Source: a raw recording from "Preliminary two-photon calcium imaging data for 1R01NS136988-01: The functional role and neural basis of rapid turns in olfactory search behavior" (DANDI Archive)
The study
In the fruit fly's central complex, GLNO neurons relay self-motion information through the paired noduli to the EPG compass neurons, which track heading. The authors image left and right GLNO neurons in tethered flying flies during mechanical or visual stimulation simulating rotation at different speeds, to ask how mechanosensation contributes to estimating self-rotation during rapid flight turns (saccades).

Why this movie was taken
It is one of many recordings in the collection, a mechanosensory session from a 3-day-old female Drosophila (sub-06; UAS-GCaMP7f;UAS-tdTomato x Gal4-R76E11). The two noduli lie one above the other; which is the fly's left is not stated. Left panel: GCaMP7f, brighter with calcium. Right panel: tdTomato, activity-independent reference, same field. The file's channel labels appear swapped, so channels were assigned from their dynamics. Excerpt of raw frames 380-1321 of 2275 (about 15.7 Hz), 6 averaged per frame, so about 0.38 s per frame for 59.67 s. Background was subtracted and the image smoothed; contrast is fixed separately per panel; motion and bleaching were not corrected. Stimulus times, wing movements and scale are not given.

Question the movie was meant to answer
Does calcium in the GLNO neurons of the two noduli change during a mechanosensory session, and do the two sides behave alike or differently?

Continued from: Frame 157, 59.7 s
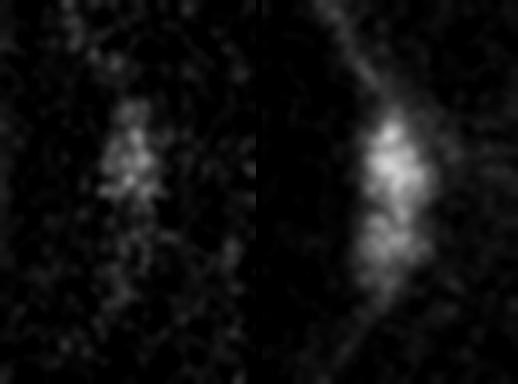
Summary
GLNO terminals in the paired noduli are thought to bring self-rotation signals toward the EPG compass. An imbalance between the sides could encode turn direction and speed. Here, GCaMP7f in the two noduli mostly rose and fell in opposition for 60 s (correlation about -0.46). The upper terminals led at 0 s and the lower took over at 3.1 s. The upper regained the lead by 4.6 s and the lower by 8.4 s. Such exchanges continued throughout, with strong upper bursts at 19.9, 39.4, 46.3, 53.6 and 57.8 s and lower bursts at 12.6, 18.0, 22.2, 31.0, 37.1, 41.7, 45.9, 50.5 and 55.1 s. Some handovers took under a second (18.7 and 40.9 s), while others passed through shared quiet (2.3-2.7, 21.8 and 51.3-52.0 s). Both sides were also active together at times (10.3, 24.1 and 45.9 s). By 59.7 s only weak upper activity remained. tdTomato stayed visible on both sides, so the main reversals were calcium changes. Graded, signed drive to each side is the likeliest explanation.

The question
The movie answers this partly. Calcium clearly changes in both noduli, and the sides usually behave differently. The upper is bright and the lower weak at 0 and 19.9 s, while the lower dominates at 8.4 s with tdTomato bright in both. At 36.7 s the lower leads but the upper keeps intermediate calcium, so opposition is not complete. At 59.7 s both are low despite good labelling. Tissue shifts alter signal size, and the tdTomato channel rises slightly on whichever side is active, probably through GCaMP7f leak, so it is an imperfect reference and weak differences are less secure. Four recordings from other flies, two mechanosensory and two visual, show the same opposition, so alternation alone does not point to a mechanical cause. Without stimulus times, wing records or left-right identity, the movie cannot show that mechanical input caused the changes or which turn direction each side prefers.

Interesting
1. The sides may be driven separately as well as oppositely. Shared quiet and overlap argue against a strict flip-flop, with moderate confidence, since sensor decay and averaging could create some overlap. Faster imaging while silencing one side's GLNO neurons would test whether the other is released.

2. Upper-side phases outlast lower ones. Measured at half of each side's own range, so that labelling matters little, upper episodes average 1.6 s and reach 3.8 s, while lower ones average 0.9 s and never exceed about 1.5 s. This could mean a turning bias or unequal stimuli. Confidence is moderate for this fly; compare responses to matched left and right rotations across flies.

3. Large tissue shifts mark lower-side bursts. All six, at 3.1, 7.6, 17.2, 36.3, 40.9 and 44.8 s, met a strong lower burst with or within about a second of them, more than expected by chance, though the bursts at 12.6, 22.2, 31.0, 50.5 and 55.1 s had no large shift. A mechanical stimulus, or an active turn, could move the brain and drive one side. Confidence is moderate for the association and low for its cause. Lower bursts themselves keep no fixed period. Motion-corrected traces aligned to stimulus and wingbeat records, including trials without stimulation, would separate these possibilities.

